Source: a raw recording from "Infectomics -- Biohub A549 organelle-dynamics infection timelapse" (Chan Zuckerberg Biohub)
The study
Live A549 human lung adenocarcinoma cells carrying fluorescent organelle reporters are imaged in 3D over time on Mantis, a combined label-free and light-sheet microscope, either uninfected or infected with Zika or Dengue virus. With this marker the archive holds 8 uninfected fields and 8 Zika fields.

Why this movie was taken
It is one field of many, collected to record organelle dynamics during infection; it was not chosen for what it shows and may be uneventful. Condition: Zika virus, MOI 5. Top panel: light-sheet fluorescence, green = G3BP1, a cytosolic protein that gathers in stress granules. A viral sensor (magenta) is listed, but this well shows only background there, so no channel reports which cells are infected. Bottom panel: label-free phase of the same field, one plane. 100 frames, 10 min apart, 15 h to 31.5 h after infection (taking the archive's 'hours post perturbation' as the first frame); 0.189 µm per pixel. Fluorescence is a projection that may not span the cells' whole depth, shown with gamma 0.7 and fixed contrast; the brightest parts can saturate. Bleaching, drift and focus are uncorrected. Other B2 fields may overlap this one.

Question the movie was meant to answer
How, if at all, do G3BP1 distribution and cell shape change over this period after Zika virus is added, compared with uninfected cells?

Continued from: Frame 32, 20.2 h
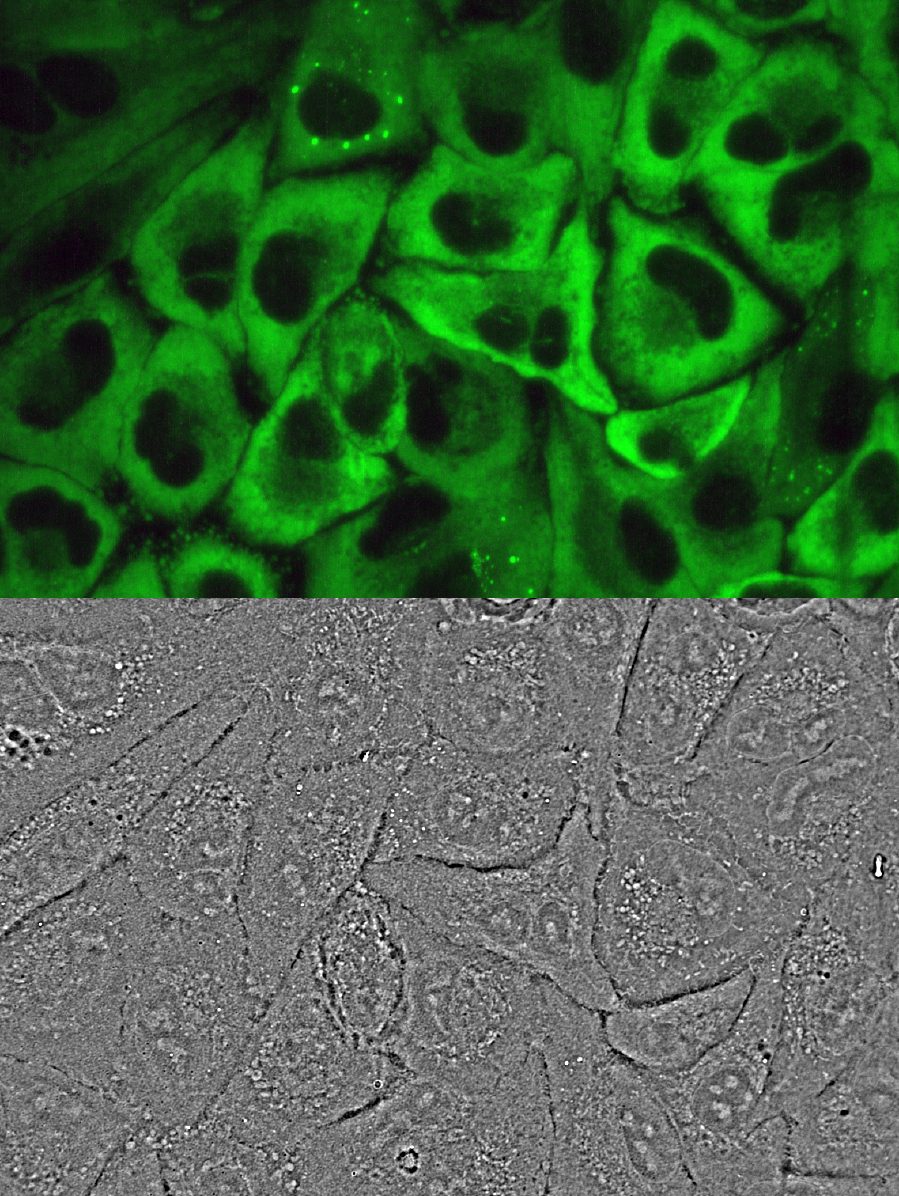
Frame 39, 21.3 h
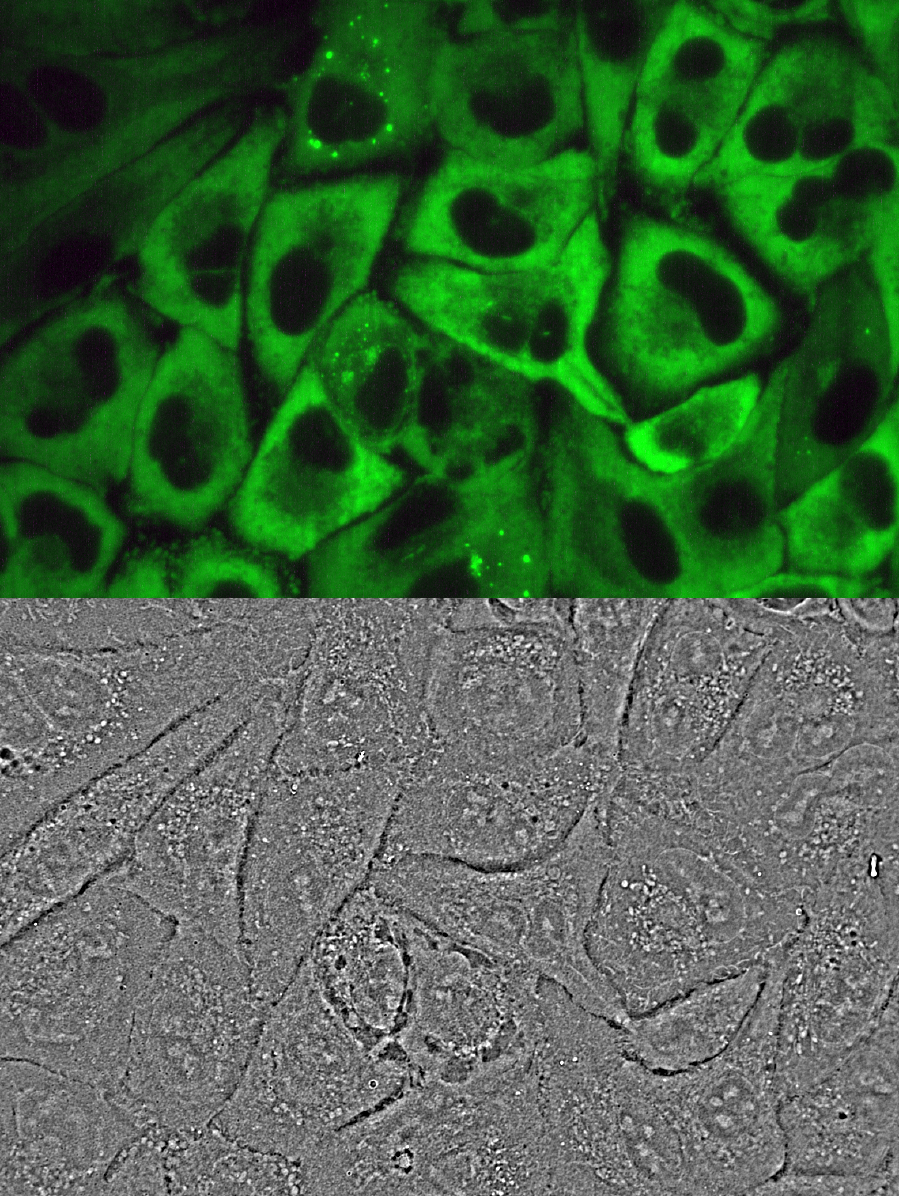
The oval cell left of centre is under stress rather than dividing, because G3BP1 stays out of its nucleus throughout. Between 20.7 and 21.0 h its hazy perinuclear G3BP1 resolves into discrete puncta, probably stress granules forming. Phase shows coarse dark bodies between its nucleus and its margin while its outline holds, suggesting vacuoles more than retraction.

Its right-hand neighbour follows: from about 21.0 h rounded, G3BP1-free pockets spread around its edge, matched in phase by vacuole-like bodies, yet it gains no clear puncta. In other work, Zika swells ER into large vacuoles in a paraptosis-like death (PMC6971992); that could apply here, but fluid-filled gaps or macropinosomes could look alike. Contact with the first cell could mean local spread, though this is a guess without an infection marker. Both nuclei still exclude G3BP1, so neither cell shows clear death.

The top cell keeps its puncta, and the dim lower cell's include larger bodies, consistent with fusion or growth. The right-hand dim cell's puncta thin to a few while its diffuse G3BP1 remains and a faint G3BP1 patch forms beside its nucleus, so its granules are probably dissolving or being gathered.

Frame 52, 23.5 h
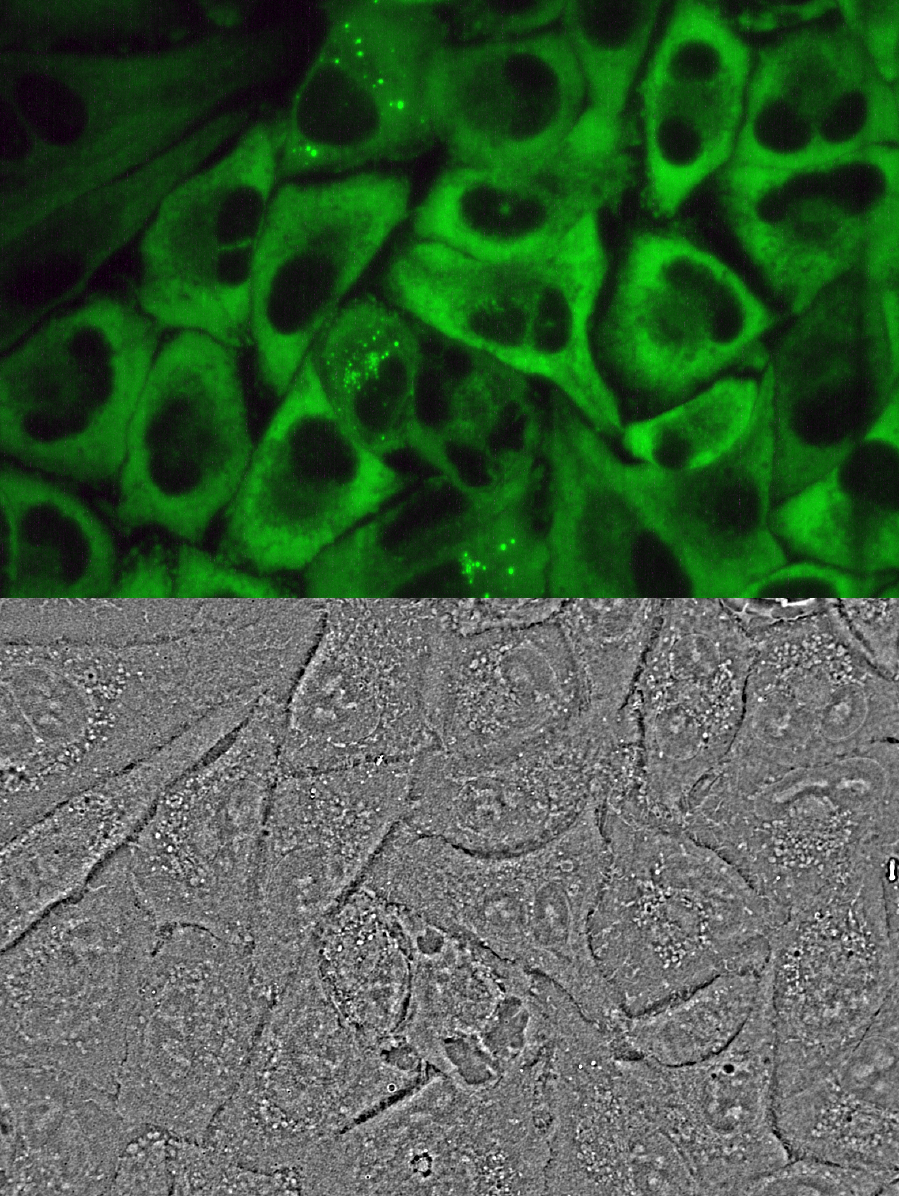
The stress response stays confined to a few cells while vacuolation advances in one. Left of centre, the oval cell condenses more G3BP1: its scattered puncta become a brighter cluster beside the nucleus, consistent with continued stress-granule assembly. Its right-hand neighbour still forms no clear puncta. Instead, its many small G3BP1-free pockets give way by 22.0 h to a few large ones, matching smooth, sharply rimmed bodies in phase. This favours swelling and fusion of fluid-filled vacuoles over simple retraction gaps, though ER and endosomal origins remain open. The cell stays attached without bursting, so death is not shown.

The top cell's granules last and spread away from its nucleus, and the dim lower cell keeps its own, suggesting sustained rather than brief stress. The dim cell on the right takes another path: its puncta are nearly gone by 22.0 h, and one diffuse G3BP1 patch stands beside its nucleus from 21.5 to 22.5 h before fading by 23.2 h. Such a patch could be cytosol or RNA gathered near the centrosome or near viral replication sites; nothing here identifies it.

Other neighbours remain essentially diffuse; slight overall dimming may be bleaching or focus.

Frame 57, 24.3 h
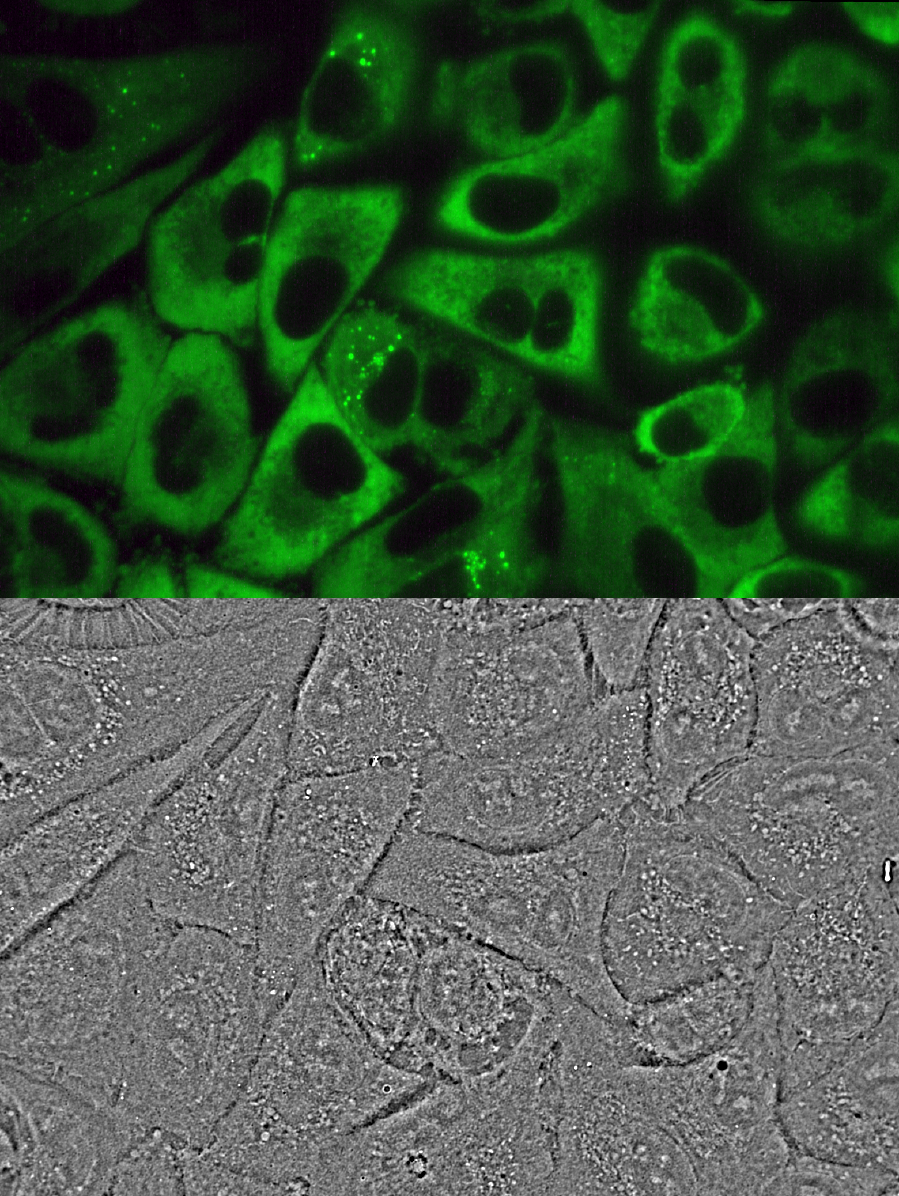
More cells now condense G3BP1, and the vacuolated cell keeps its vacuoles while gaining its first fine granules. The large dim binucleate cell shows scattered puncta again from about 23.8 to 24.0 h. The cell below the small bright one gains fine puncta by 24.2 h. Both changes precede the depth shift at 24.3 h, which explains the wide dark moats on the right, since phase still shows cells meeting there. New stress-granule assembly is likely, though the dim cell's earlier puncta may simply have returned to focus.

In the vacuolated cell, fine G3BP1 puncta appear beside the nucleus from 23.8 h, so it no longer lacks granules. Its large G3BP1-free pockets become smaller and partitioned, but phase still shows several smooth bodies along its lower margin at 24.2 h and two at 24.3 h. The vacuoles are therefore dividing or partly emptying rather than resolving, and their fainter outline in G3BP1 at 24.3 h owes something to the depth shift.

The small bright cell contracts, leaving G3BP1 beads along its retreating edge by 24.2 h, probably retraction remnants or blebs, while its nucleus still excludes G3BP1.

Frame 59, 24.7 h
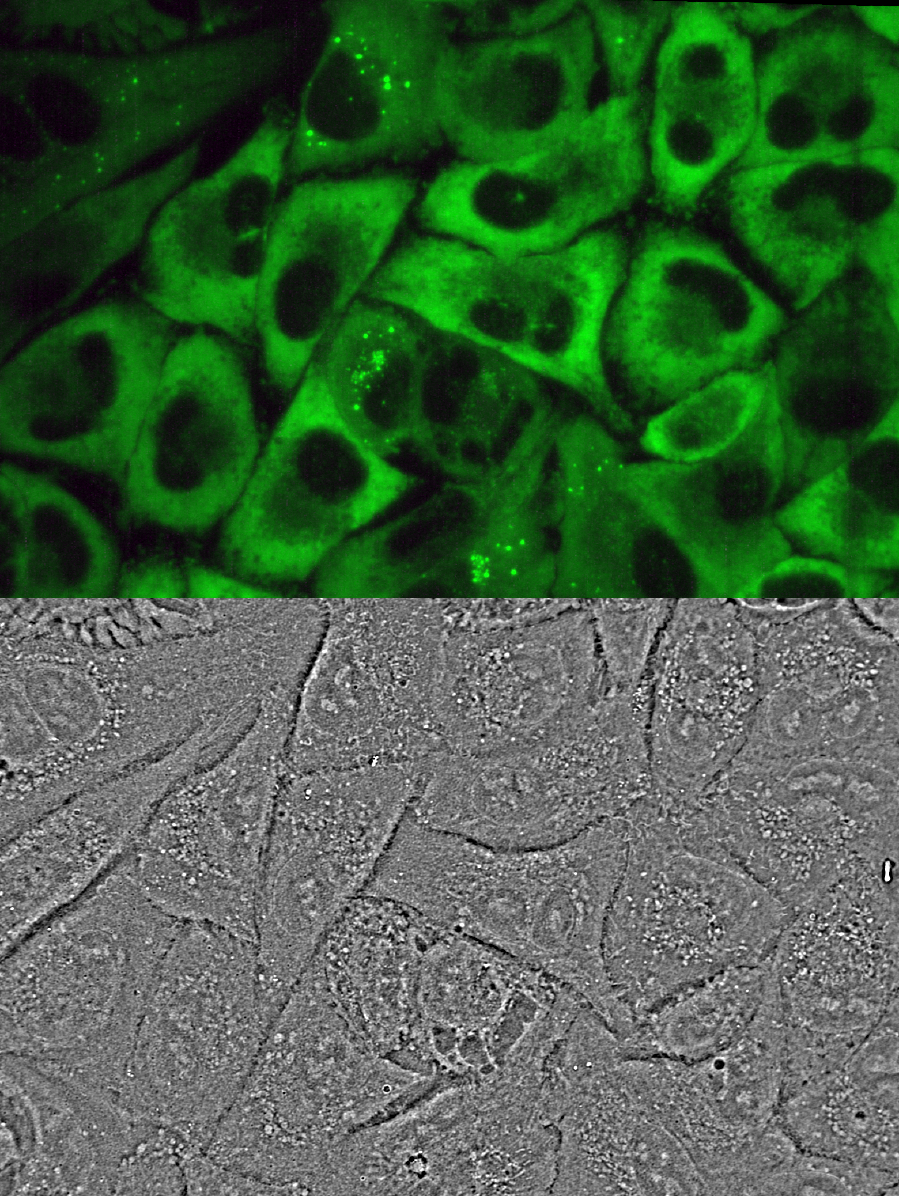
The stress response continues in the same few cells, and the cell below the small bright one strengthens the case for granule assembly. Its fine G3BP1 specks give way by 24.5 h to fewer, brighter puncta that persist at 24.7 h, consistent with small stress granules fusing or growing, although the section also moves deeper. That shift, the reverse of the one at 24.3 h, restores G3BP1 to the cell borders, so most neighbours are still diffuse and have not re-spread.

The vacuolated cell keeps several smooth, partitioned bodies along its lower margin in phase, matching G3BP1-free pockets, and its fine puncta persist with a denser group beside the nucleus. Vacuolation and G3BP1 condensation therefore coexist in this cell, which remains attached.

The small bright cell's nucleus looks filled with G3BP1, but cytoplasm beneath it could explain this; envelope breakdown is not shown. Intranuclear spots sharpen in this deeper section, favouring envelope folds near the nuclear base.

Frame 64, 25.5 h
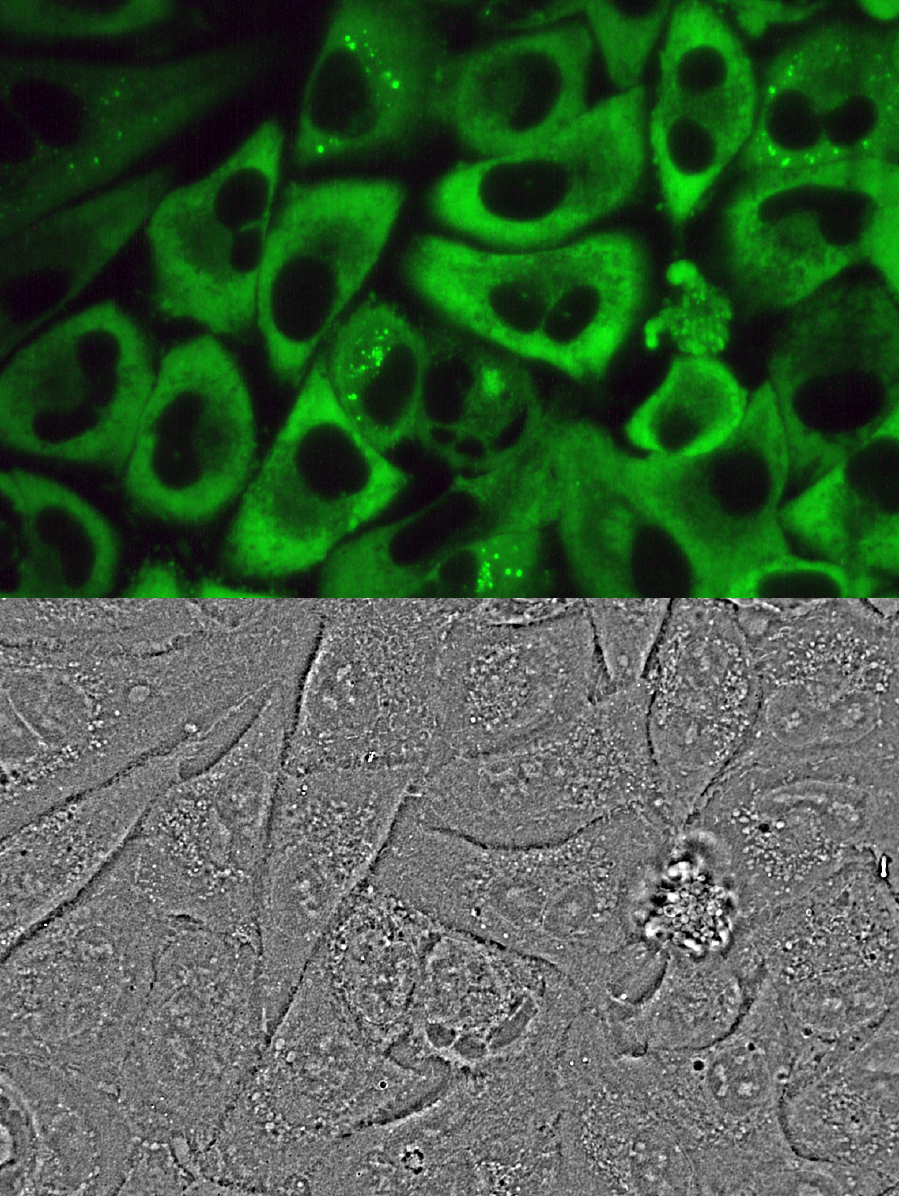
The large lobed-nucleus cell right of centre dies, probably by apoptosis. It is still spread at 24.8 h, but by 25.0 h it has torn away from its neighbours, shrunk to a ruffled mass and lost its clear nuclear exclusion of G3BP1. Large blebs follow at 25.2 h, then a cluster of small phase-dense bodies by 25.3 to 25.5 h. Caspase-driven ROCK contraction would produce this sequence, and G3BP1 retained in the blebs argues against early lysis; no paired daughters appear, so this is not division. The cell showed no clear granules beforehand, so visible condensation is not a required step toward death here. Zika is a plausible trigger, but uninfected A549 cells can also die sporadically.

G3BP1 also redistributes in a second way. The vacuolated cell gathers it into a bright patch beside the nucleus from 24.8 h, and the cell below the small bright one does so from 25.0 h as its puncta fade. In other work G3BP1 partly overlaps Zika replication sites (PMC6613768), but a centrosomal aggregate could look the same.

The small bright cell expands into the vacated space, and its nucleus again excludes G3BP1. The top-right binucleate cell abruptly gains perinuclear puncta between 25.3 and 25.5 h, probably new stress granules.

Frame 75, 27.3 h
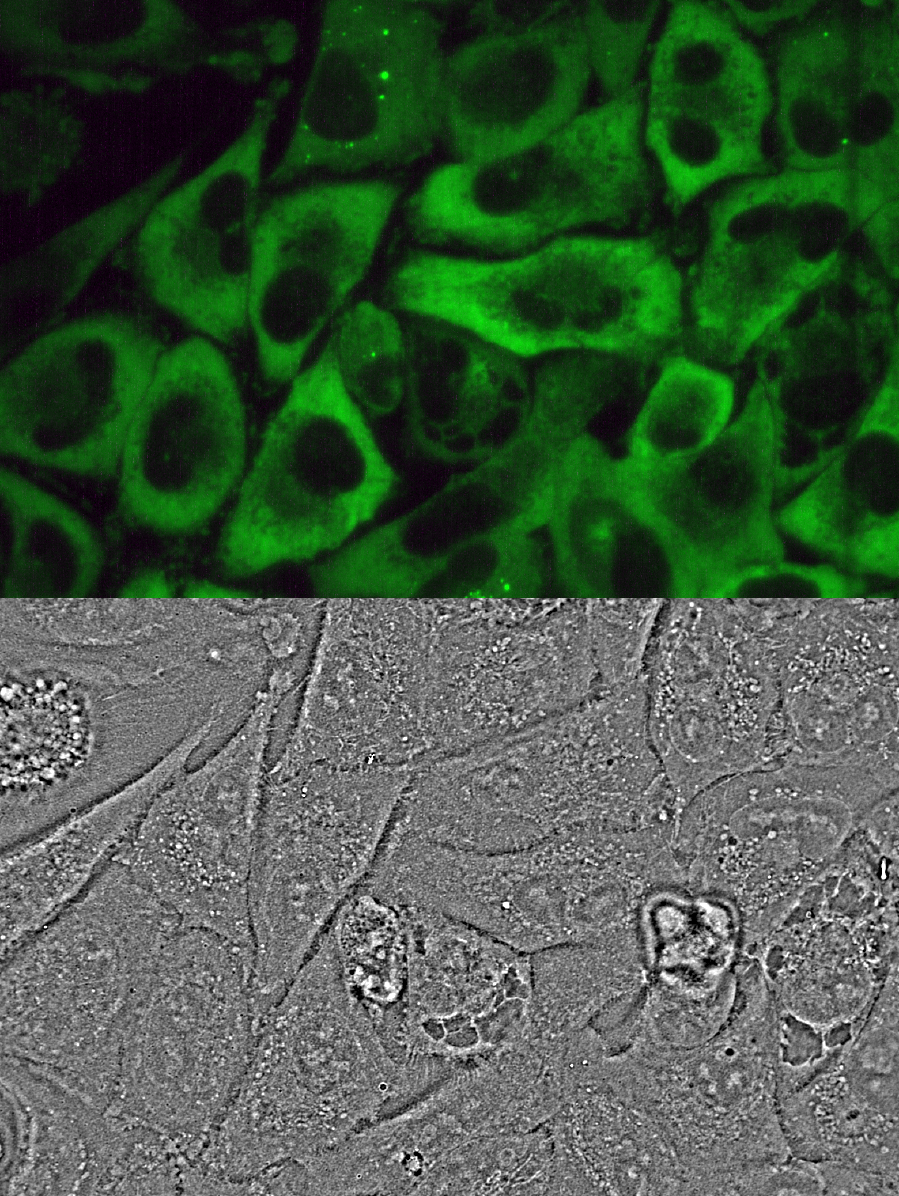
Damage now outpaces granule assembly. The large dim binucleate cell, which carries puncta to the last, collapses between 26.7 and 26.8 h into a blebbed, phase-dense mass, leaving retraction fibres and beads, so death is probably apoptotic. The oval cell left of centre shrinks abruptly between 26.3 and 26.7 h and loses nearly all its puncta, while its diffuse G3BP1 remains. Granules may dissolve as it fails, but its nucleus is still visible, so death is not certain.

The dim cell on the right, which formed granules at 20.2 h and then lost them, becomes vacuolated: small pockets line its margin by about 26.2 h and are large and partitioned by 26.7 h. It does not touch the first vacuolated cell, which weakens the contact-spread idea and makes virus-driven swelling more plausible. Two other cells keep a bright G3BP1 patch beside the nucleus: the first vacuolated cell and the one below the small bright cell.

The lobed-nucleus corpse rounds into smooth bodies by 27.3 h and its G3BP1 leaves the section as neighbours spread beneath it, so it may have been lifted out; lysis is not shown. Puncta also dwindle in the top-right and lower cells.

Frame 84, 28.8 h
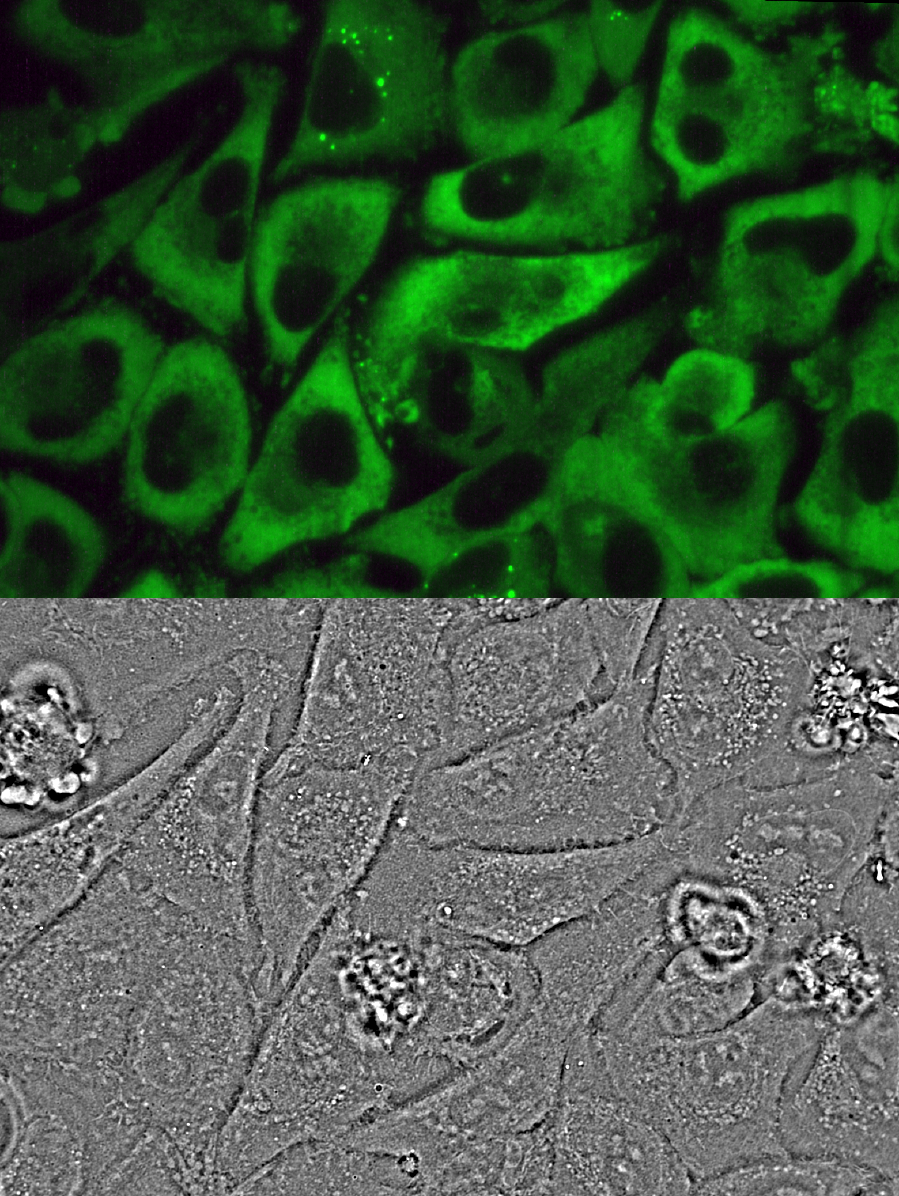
Death now reaches three more cells, and all three had formed G3BP1 puncta earlier. The oval cell left of centre breaks into phase-dense fragments by 27.7 h, settling the earlier doubt; its granule loss preceded collapse by about an hour. The dim vacuolated cell on the right, granular at 20.2 h, narrows by 28.0 h and is blebbing by 28.2 h. The top-right binucleate cell, which gained puncta at 25.5 h, keeps few of them but builds a bright G3BP1 cap on one nucleus by 27.8 h and has collapsed by 28.3 h. All end as clusters of blebs, so apoptosis is likely, even after vacuolation.

Granules are still no strict timer. The first vacuolated cell stays attached, and its pockets shrink to slits in both channels by 28.8 h, while the top cell keeps its granules after ten hours without rounding. Differing viral load or stress signalling could explain this, but infection is unmarked.

The large dim cell's corpse forms smooth blisters yet still holds diffuse G3BP1 and puncta, and a G3BP1-filled remnant of the lobed-nucleus corpse is visible at 28.3 h, so neither has emptied by lysis. The bright central cell spreads toward the oval cell's remains, while most other neighbours stay diffuse.

